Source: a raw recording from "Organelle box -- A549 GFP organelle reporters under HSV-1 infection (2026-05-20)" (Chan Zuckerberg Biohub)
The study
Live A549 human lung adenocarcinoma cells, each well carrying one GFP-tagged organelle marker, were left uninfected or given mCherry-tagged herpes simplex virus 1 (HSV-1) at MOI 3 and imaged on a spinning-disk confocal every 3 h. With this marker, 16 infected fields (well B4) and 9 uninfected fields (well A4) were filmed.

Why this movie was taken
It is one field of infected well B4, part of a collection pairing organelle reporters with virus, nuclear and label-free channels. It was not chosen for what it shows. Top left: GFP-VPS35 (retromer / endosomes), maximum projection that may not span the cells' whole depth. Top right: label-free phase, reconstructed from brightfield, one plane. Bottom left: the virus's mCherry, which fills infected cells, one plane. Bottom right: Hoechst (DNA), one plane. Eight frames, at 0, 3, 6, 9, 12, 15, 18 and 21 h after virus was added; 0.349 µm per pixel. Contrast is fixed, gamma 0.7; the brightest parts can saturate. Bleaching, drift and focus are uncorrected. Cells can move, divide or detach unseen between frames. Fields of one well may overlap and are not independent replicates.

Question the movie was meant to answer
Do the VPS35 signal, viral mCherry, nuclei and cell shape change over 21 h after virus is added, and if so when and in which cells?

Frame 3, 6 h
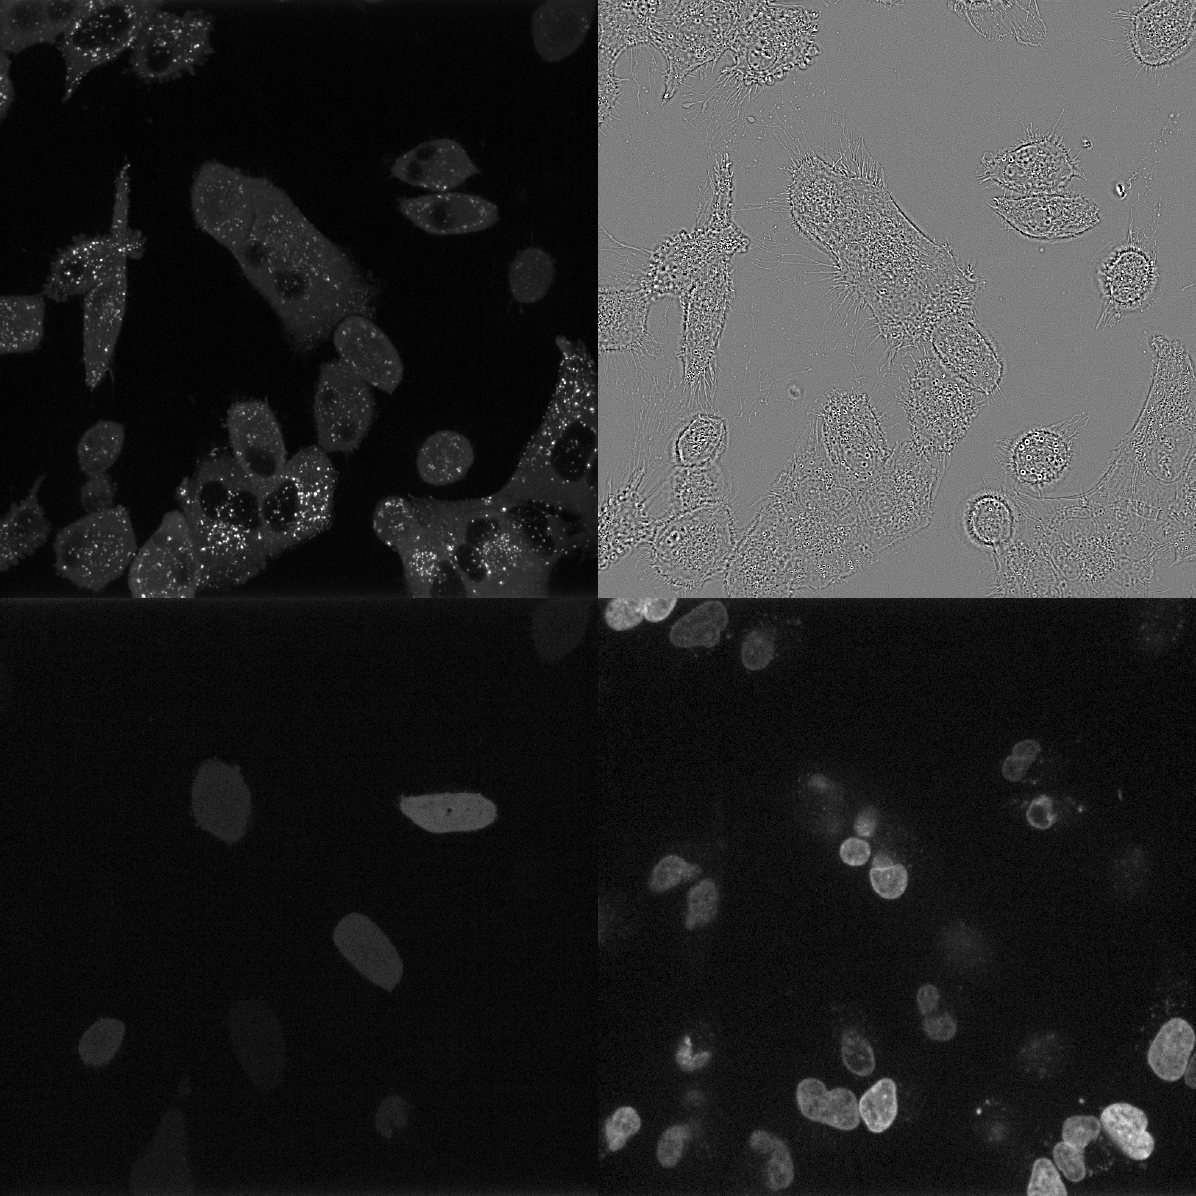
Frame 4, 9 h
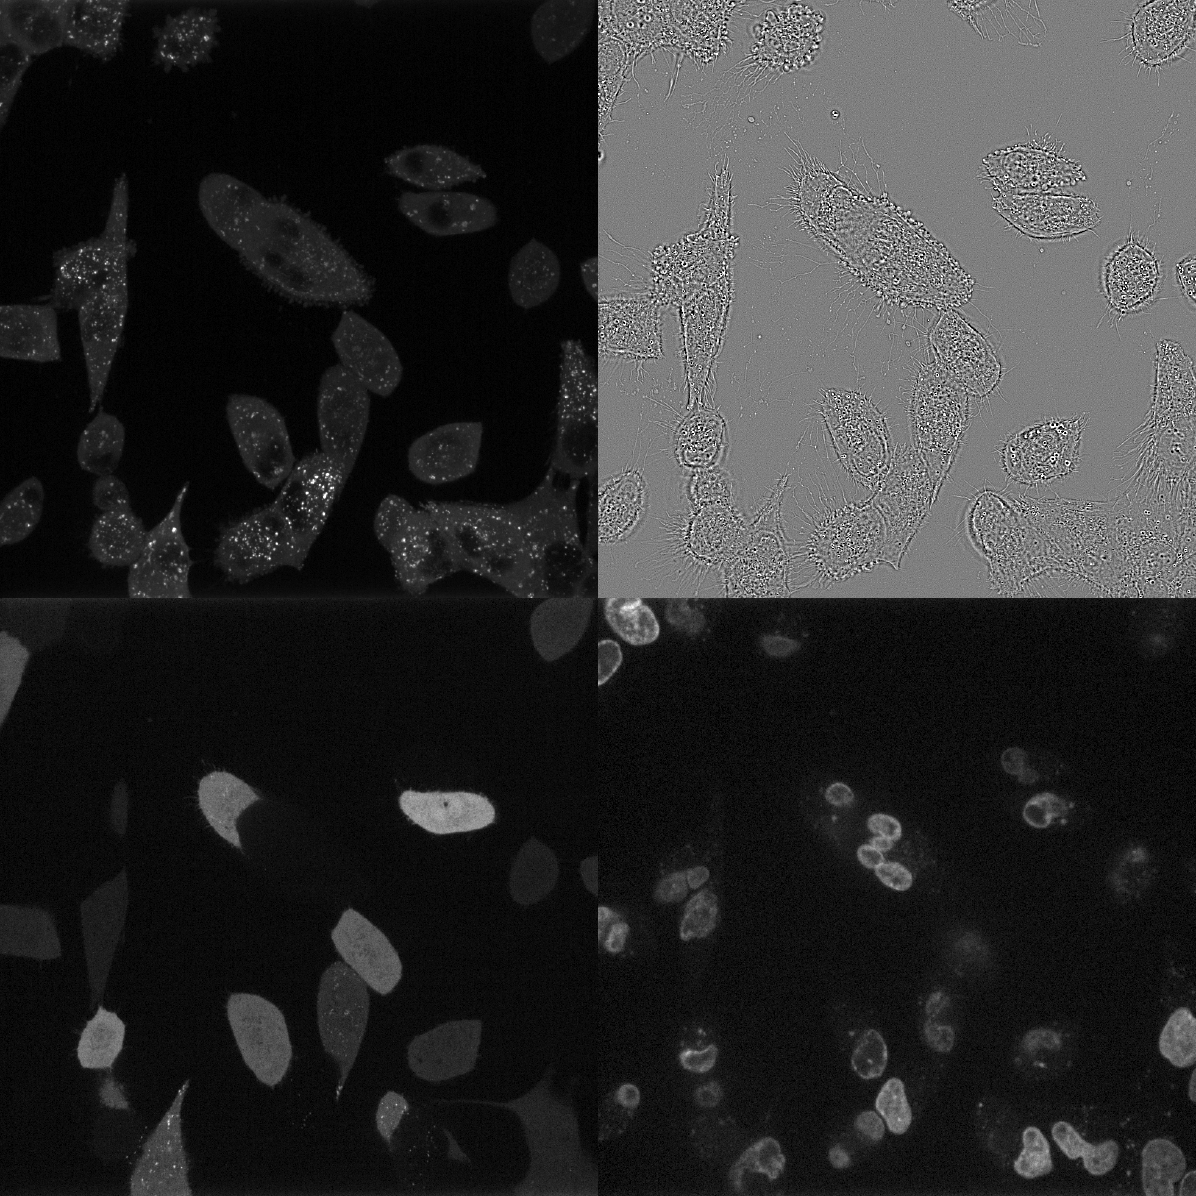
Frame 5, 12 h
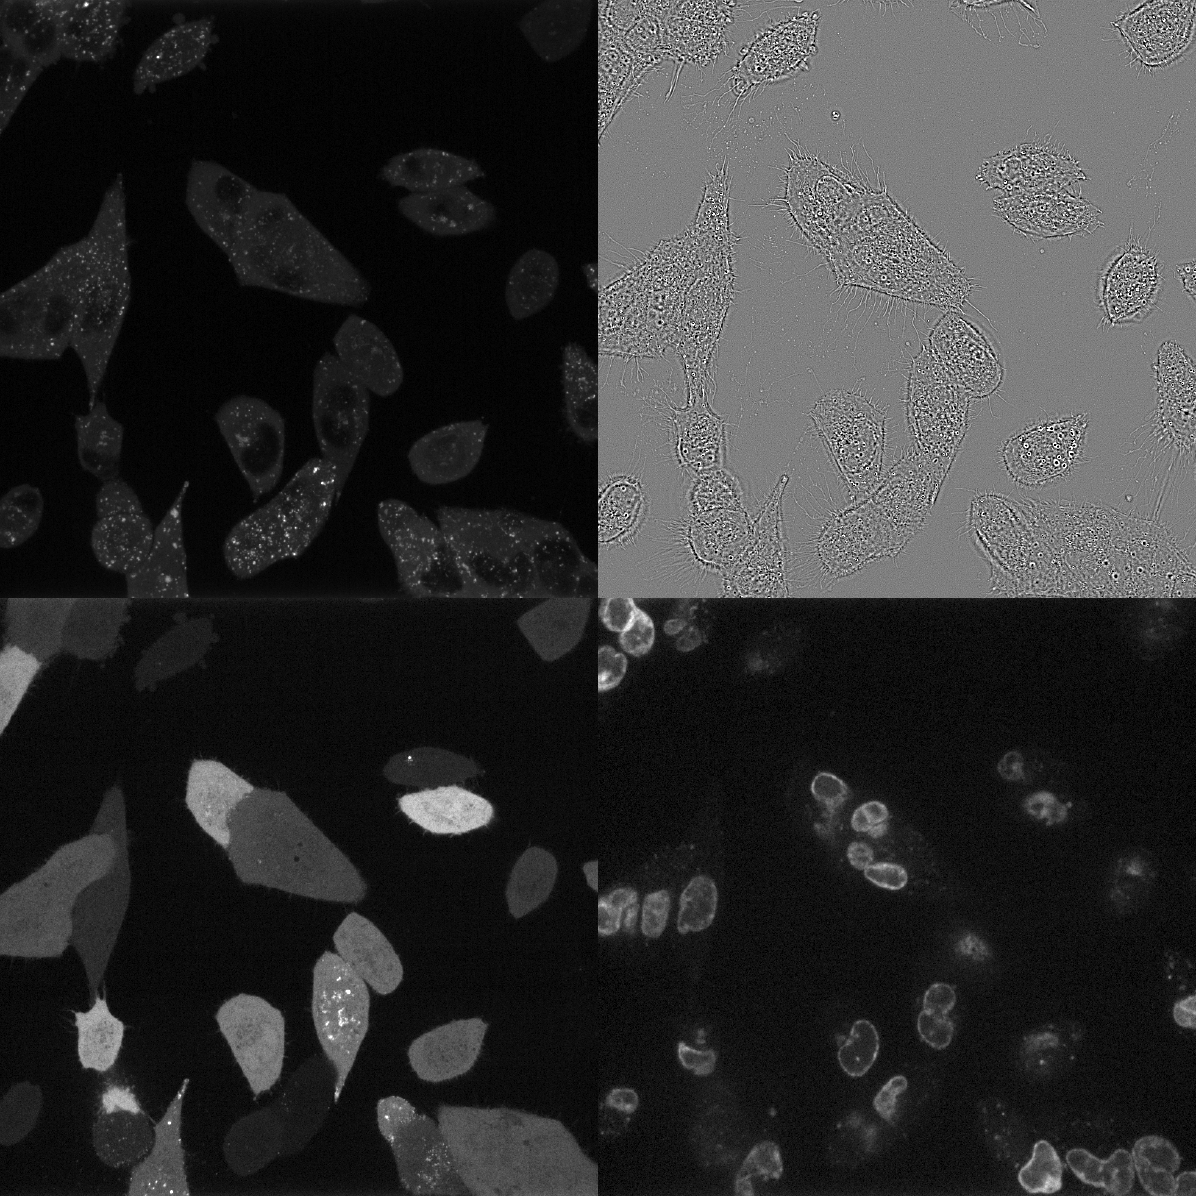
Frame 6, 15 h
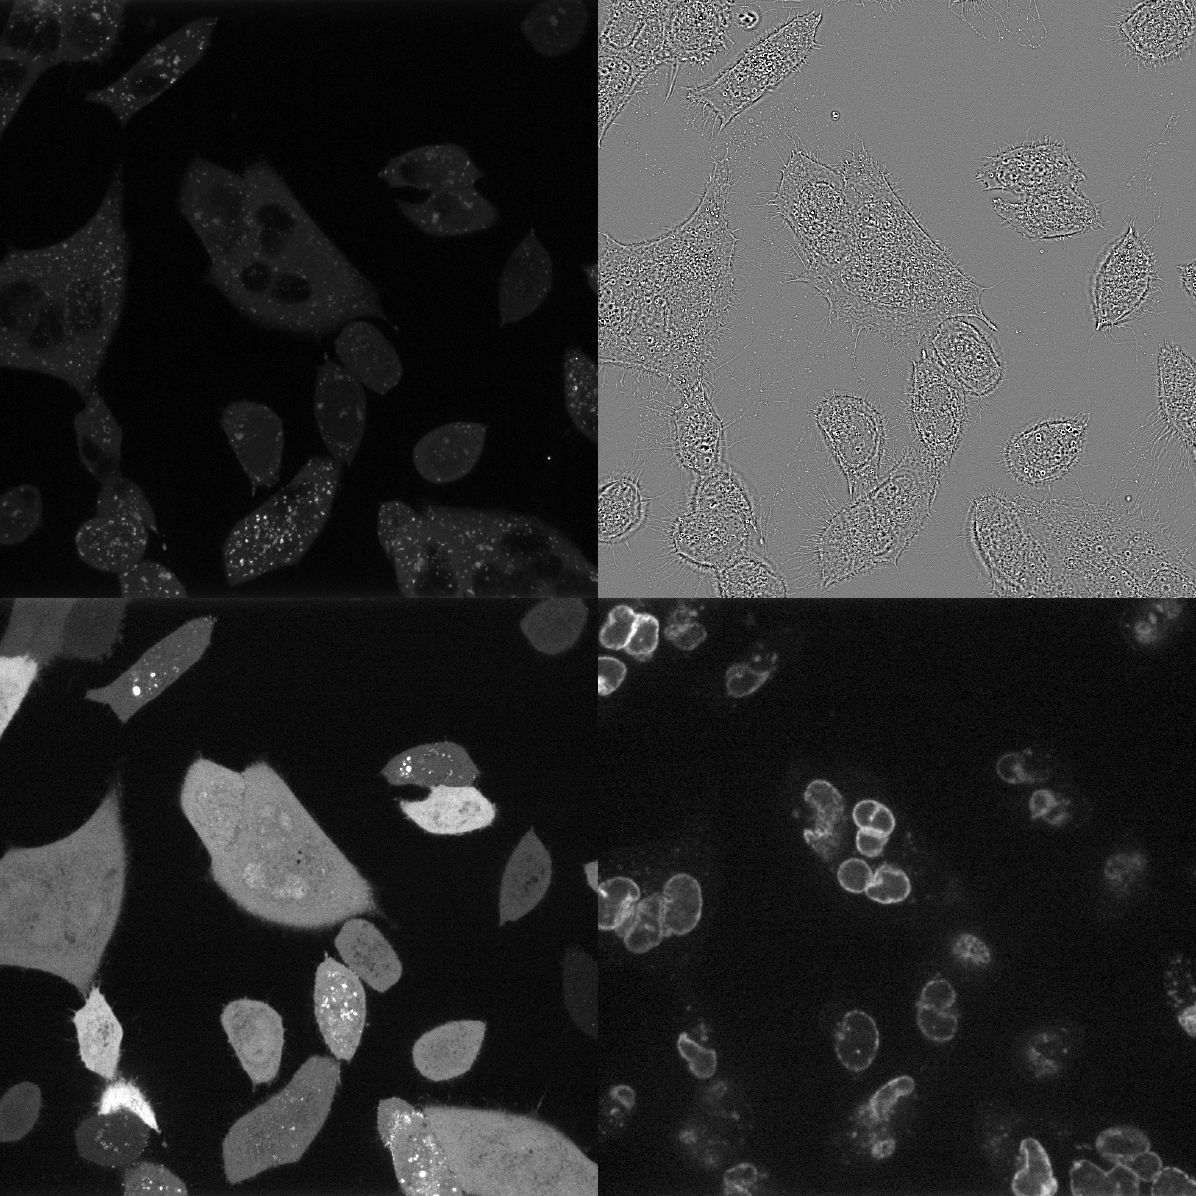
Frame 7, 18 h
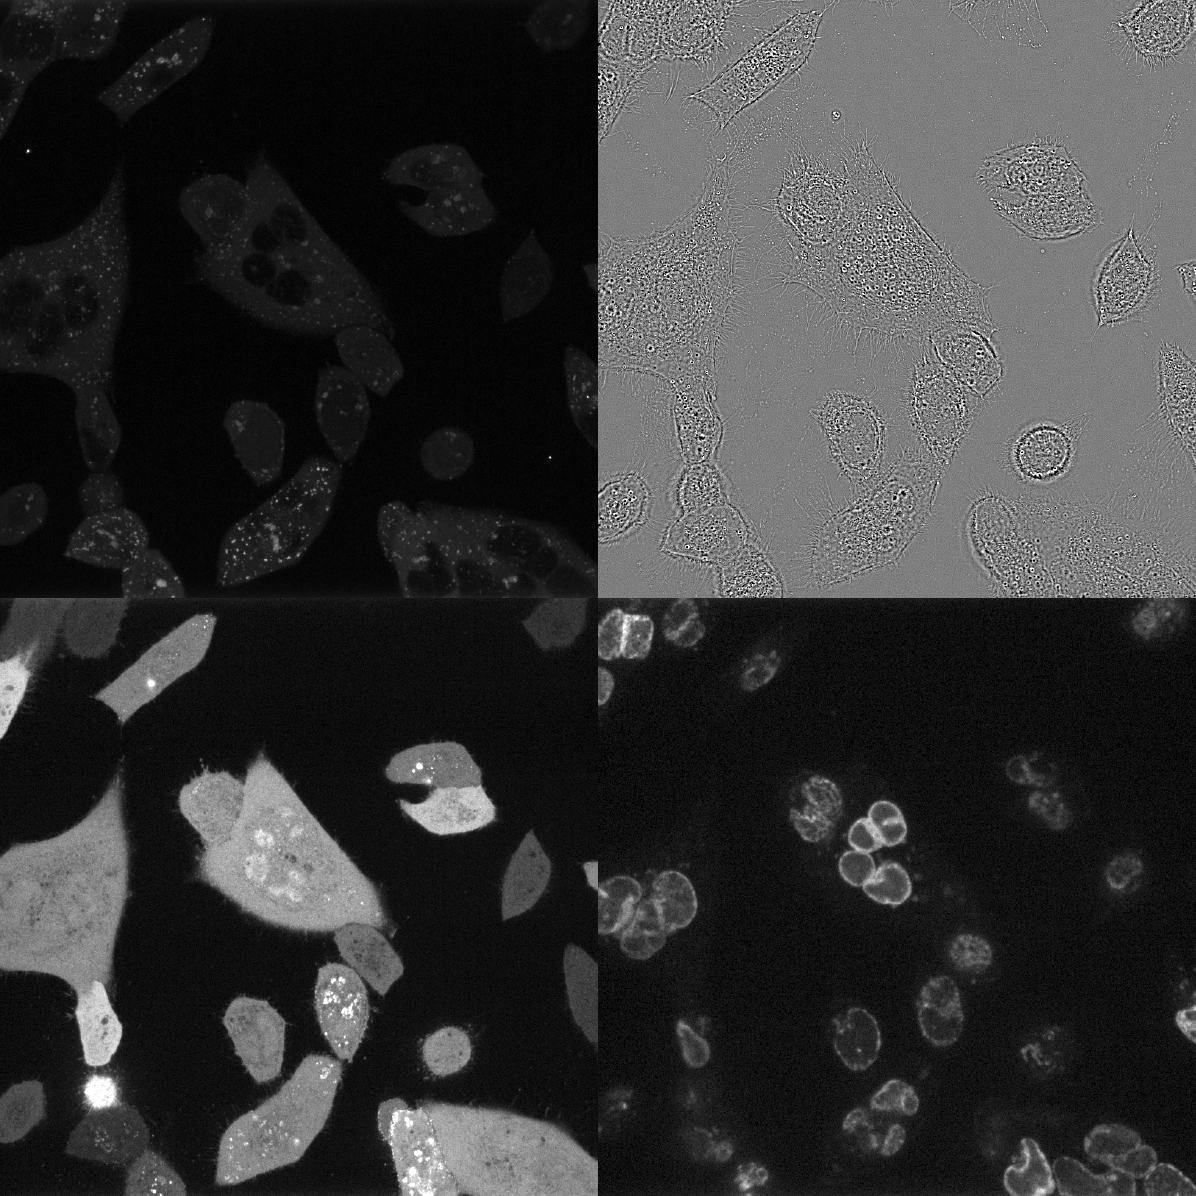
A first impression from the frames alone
Neighbours with unequal mCherry become single evenly filled bodies with grouped nuclei. Seen: a dim spindle and a brighter body with a clear edge at 12 h are one even body by 15 h, with nuclei drawn into a cluster. A similar change occurs at lower right by 12 h and in the lower island by 15 h. Established: HSV-1 gB, gD, gH and gL can fuse cells. Inference: fusion mixes the cytoplasm, so some cells counted as positive may have gained reporter by mixing rather than by their own viral expression.

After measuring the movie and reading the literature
Infected neighbours merge into shared, multinucleate bodies
In one field of herpes-infected lung cells, brightness borders at four cell contacts vanished within 3 hours and stayed gone, which fits cell fusion, while nine other infected contacts examined kept their borders.

What could not be tested comes first. No membrane marker, second cytoplasmic dye, mCherry z-stack, rapid imaging or fusion-defective virus exists here. Conservation of mCherry, the reader's own check, came out uninformative: the signal at the left rose 2.6-fold across the spindle's joining with no dilution of the brighter body. Uninfected fields have no mCherry, so a need for infection is not shown.

The observation itself holds, at four contacts in three places. At 9 h on the left a square cell expresses mCherry, a middle cell is at background and a spindle is weakly positive. By 12 h square and middle share one level, about 160, while the spindle stays at about 73 behind a sharp border. By 15 h the spindle has joined: one outline, one level of 250-300, nuclei touching, no obvious seam in phase. At lower right a cell at about 3 and its neighbour at about 45 are equal (167 vs 166) at 12 h. The island loses a smaller 1.5-fold border by 15 h.

Evenness by itself misleads. The central pair measures only x1.10 at 15 h, no different from fused cells, then separates to x1.55. A B4_13 chain and the spotty cell also pass through near-evenness. The four contacts differ in that no border line is visible and none returns by 21 h, whereas all nine comparison contacts keep or regain one. Contacts were chosen by eye and assessed unblinded. A broad gradient remains across the lower-right body, up to about 1.2-fold at 21 h, without a line.

Cell fusion is the best explanation (90% left, 85% lower right, 70% island). Independent catch-up is the main rival, because unmerged cells can brighten as fast. That viral glycoproteins did it is established biology applied here, untested in these images.

The further claim, that some cells become positive only by mixing, is not shown. The spindle was already positive before joining; at most two partners were at background 3 h earlier, and their own expression remains possible.

No lasting border loss was found at seven contacts in three other infected fields of the same well. The mCherry plane is single, so projection did not create the merging; reduction could hide a very thin border, but it did not hide the comparison borders.

The nearest opened papers already report HSV-1 syncytia, fusion between infected cells and transfer of label. What remains is a small tracked example in A549 cells and a practical caution: single-cell counts here should check for joined bodies, using borders that stay lost over several frames.

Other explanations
1. Independent catch-up without fusion (about 8% left, 12% lower right, 25% island).
- For: several comparison contacts also became nearly even for one or two frames (central pair x1.10 at 15 h; B4_13 chain x1.15-1.24 at 12-15 h; spotty x1.19 at 15-18 h), so temporary evenness is common. Unmerged cells can rise as fast as the dim partners: the central large cell about 13 to 143 and the far chain cell 10 to about 127 from 9 to 12 h.
- Against: these contacts show or regain borders (x1.48-1.57 by 21 h), while the four do not. In 384 pairs of hand-picked cells differing 1.8-fold at 12 h, 4 were within 10% at 15 h and 0 for two frames; from 9 h, 3 of 444 for two frames and 1 of 444 for three. That model used mostly non-touching cells and repeated pairs, so it is only a guide.

2. Overlap in the single mCherry plane (about 3%). For: the middle cell interrupts the spindle's signal at 9 h. Against: later evenness reaches the spindle tip and lasts three frames.

3. Multinucleation by failed division. The central large cell has a four-nucleus cluster from the start, so grouped nuclei alone prove nothing; it does not explain border loss.

4. Bridges or incomplete fusion: not separable at 3 h steps.

5. Focus, drift, gamma or saturation (under 1%): borders persist elsewhere in the same frames.

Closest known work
Nearest: PMC4488439 (opened, passages read). HSV-1 R7020 at MOI 1 forms syncytia in vascular smooth muscle cells, with fusion continuing at 24 h, and calcein dye passes from blood cells into syncytia; it says wild-type HSV-1 rarely does this in vitro. Same: HSV-1 syncytia and label mixing. Differs: cell type, engineered strain, stills.

PMC5962101 (opened, passages read): fusion is rare in HSV-1 infection; Syn mutants or salubrinal raise it; salubrinal-treated wild type and gKsyn virus favour infected-infected fusion. Differs: mostly Vero cells, fixed counts at 12-24 h.

PMC4431828 (opened, passages read): VZV- and HSV-1-infected MeWo cells pass fluorescent protein into axons, attributed to fusion. Differs: axons, mainly VZV.

PMC5676043 (opened, keyword passages only): time-lapse single-cell HSV-1 reporter study; no passage on cell-cell fusion found.

PMC10892784 (search abstract only, not opened): strain ANG hyperfusogenic gB.

Left as new: only the tracked, stepwise joining of particular A549 cells, and the caution for reporter-based single-cell counts. The searches were few, so absence from print is not established.

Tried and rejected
- Conservation of mCherry: came out against simple mixing (sum x2.6, no dilution), so undecided.
- Diffuse GFP as second dye: uninformative.
- Single-frame evenness or step size: rejected; the unfused central pair passes at 15 h.
- Automatic merge detector: also merged the central pair wrongly and was leaky, so not used for counts.
- B4_13 chain and B4_0 neck as repeats: rejected, border lines visible.
- Nuclear grouping alone: rejected, a four-nucleus cluster exists at the start.
- GFP brightness in uninfected fields as a fusion control: not informative.
- Projection, averaging and excerpting: mCherry and Hoechst are single planes, so a projection cannot have blended the cells; image reduction and my median filters could hide a border of a few pixels, but the same processing shows borders in comparison contacts; 3 h sampling hides the event itself.

